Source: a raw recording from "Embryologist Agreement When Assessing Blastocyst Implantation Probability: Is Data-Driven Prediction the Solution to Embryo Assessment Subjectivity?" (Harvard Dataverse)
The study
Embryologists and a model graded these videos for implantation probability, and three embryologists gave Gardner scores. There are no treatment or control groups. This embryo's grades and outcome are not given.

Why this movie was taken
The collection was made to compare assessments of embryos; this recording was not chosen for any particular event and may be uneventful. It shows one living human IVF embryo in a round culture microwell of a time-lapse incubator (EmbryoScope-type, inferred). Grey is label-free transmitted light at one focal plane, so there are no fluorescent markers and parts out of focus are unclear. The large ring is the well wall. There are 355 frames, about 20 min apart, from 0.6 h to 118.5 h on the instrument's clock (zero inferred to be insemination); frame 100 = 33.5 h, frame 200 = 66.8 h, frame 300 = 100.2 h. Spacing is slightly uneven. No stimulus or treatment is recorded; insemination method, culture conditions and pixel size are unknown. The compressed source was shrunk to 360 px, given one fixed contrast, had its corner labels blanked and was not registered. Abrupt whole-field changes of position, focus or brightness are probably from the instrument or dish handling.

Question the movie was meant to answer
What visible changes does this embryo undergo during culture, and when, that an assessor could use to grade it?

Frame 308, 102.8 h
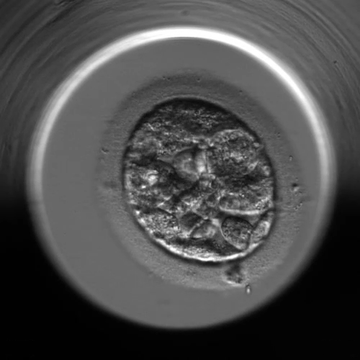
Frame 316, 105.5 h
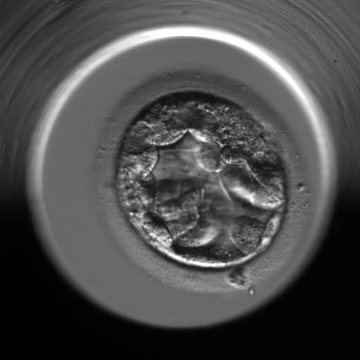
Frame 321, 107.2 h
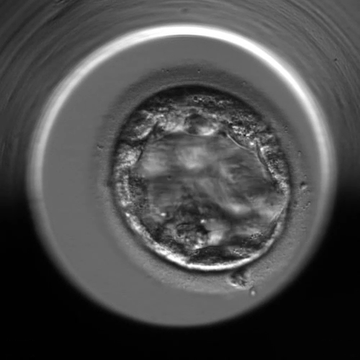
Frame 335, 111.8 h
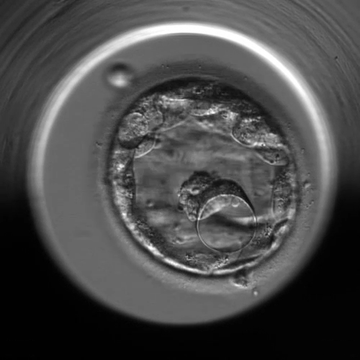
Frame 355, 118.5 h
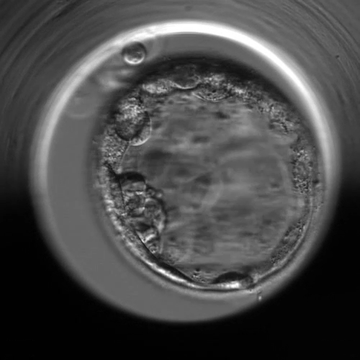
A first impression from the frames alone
The only inner cell mass candidate appears to detach, cross the cavity and spread on another wall. Frames: the lump lies beside the vesicle at 111.8 h, is free and two-lobed in mid-cavity at 114.8 h, and by 118.5 h is a mound of cell-like compartments flattened on the side wall. A rounded wall pair barely moves, so rotation of the whole embryo is an unlikely explanation. Known: the inner cell mass normally stays attached to polar trophectoderm. Inference: this could be a tethered or detached inner cell mass that re-adheres, which would bear on where polar trophectoderm is set, or a clump of excluded or dying cells that settled. A single-time grade would see an ordinary wall-attached mound.

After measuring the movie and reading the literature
A cell clump crosses the embryo's cavity
In one human embryo on day 5, a clump of cells of unproven identity, possibly the future fetus, moved from the lower side of the fluid cavity through its middle and came to lie, flattened, against a different part of the wall.

What would prove the biology cannot be run here. Identity needs lineage and death stains; detachment and adhesion need the other focal planes. What follows is one event in one embryo, absent in 3 of 3 others opened.

The movement is real. At 325-328 a broad granular mass lies on the lower wall. From 329 a large clear vesicle appears against it, and at 336-338 the lump hangs in mid-cavity with a sharp, rough outline. It then blurs for eight frames, shows a second rounded lobe, and at 347 meets the left wall with thin projections. By 355 it is a flattened mound with several cell-like compartments. Net displacement is about 75 px, by eye.

Could handling or the data form have made this? Frames are single-plane, compressed and shrunk, not projected or averaged. Compression cannot create a lump followed through consecutive frames, but the single plane can make a stalked mass look free, and VVEG_1267 shows such an appearance. Rotation is unlikely: the low and left wall turn by at most 0.5 degrees in 12 of 12 steps from 335 to 347, and a synthetic 8-degree turn is recovered. Against that, the right sector matches poorly, with one 14-degree reading at r 0.24, a right-wall landmark drifts, and direct 335-to-347 matching fails. Refocusing is unlikely: lump detail halves at 339-346 while a wall cell pair stays sharp. The landed mound recovers only part of its sharpness.

What the lump is remains open, so the interpretation is left as 'cannot tell'. A loosely held or tethered inner cell mass is my first choice at about 0.45: it is the best candidate in this plane and it spreads instead of rounding up. Drifting excluded or dying cells stand at about 0.32: the embryo was heavily fragmented early, the rim is rough and particles hang beside it. A thick cap at the top at 316 may have held other inner cells, so 'only candidate' is not established. The vesicle and the slight contraction near landing coincide in time; neither is shown to be a cause.

The dataset record reports no such event; the source paper was not found. The nearest paper opened, PMC11532623, describes loose inner cells being separated by cavitation or collapse. Left as new is one cluster moving from one wall to another and flattening there. Ten searches of open papers found no such report; that is a limited search. The practical point is narrow: in this embryo, a final frame alone would not reveal how the mound got there.

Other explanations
1. Excluded, dying or arrested cells that drifted and settled: about 0.32. For: heavy early fragmentation (supplied frames, 22-37 h), rough rim, particles. Against: flattening into a mound of smooth compartments.
2. Inner cell mass that never lost its wall contact, sliding on an out-of-plane floor or roof stalk: about 0.17. For: out of focus at 339-346; VVEG_1267 shows a wall-attached mass can look free. Against: sharp in mid-cavity at 336-338; this excludes a broad contact then, not a thin stalk.
3. Whole-embryo rotation, stage shift or refocus: about 0.03. Against: low and left wall steps within 0.5 degrees in 12 of 12 while the lump crosses; wall sharpness steady. For: poor right-sector matches and failed long-gap match; a roll about an in-plane axis is judged only from wall features staying in view.
4. Final mound is a different object: about 0.03. Against: lump visible in every frame 336-348, no second mound. For: 20-min gaps, an out-of-focus spell.

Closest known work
Nearest: PMC11532623 (opened, passages only), a review of monozygotic twinning. It says loosely connected inner cells can be separated by multipoint cavitation and fluid, and collapse/re-expansion can separate the inner cell mass (citing Payne 2007, Mio and Maeda 2008, not opened). Same: displacement of loose inner cells. Left as new: one cluster leaving one wall and coming to rest flattened on another, in one embryo.
PMC10366360 (opened, passages): strings join inner cell mass and mural trophectoderm in 81% of blastocysts studied, with vesicles moving on them. Same: a possible tether. Differs: no relocation in passages read.
PMC9366165 (opened, passages): strings and outcome; no relocation in passages read.
PMC13059644 (opened, passages): inner cell mass fragmentation and aneuploidy; no crossing in passages read.
PMC10310642 (opened, start only): cells and debris left in the zona after hatching are often abnormal; bears on rival 1.
PMC5383253 (opened): mouse hatching; searched words only in references.
PMC4682124 (not opened, abstract): two inner cell masses in one human blastocyst.

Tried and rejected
Automatic lump segmentation filled the search disc (4509 px in all 23 frames), so its centres were my seeds; dropped. The first bottom-edge detector jumped at 335-336 and gave a false 10-16 degree turn in the low and left sectors; gone with a smooth outline. Direct long-gap wall registration failed through low correlation. Upper-corner whole-field shifts disagreed, one reading up to 4.7 px and the other under 0.4 px as the embryo grew toward the first. Field jumps at 322 and 328 precede the event. A planned search on vacuoles and cysts was refused because all ten searches were used.

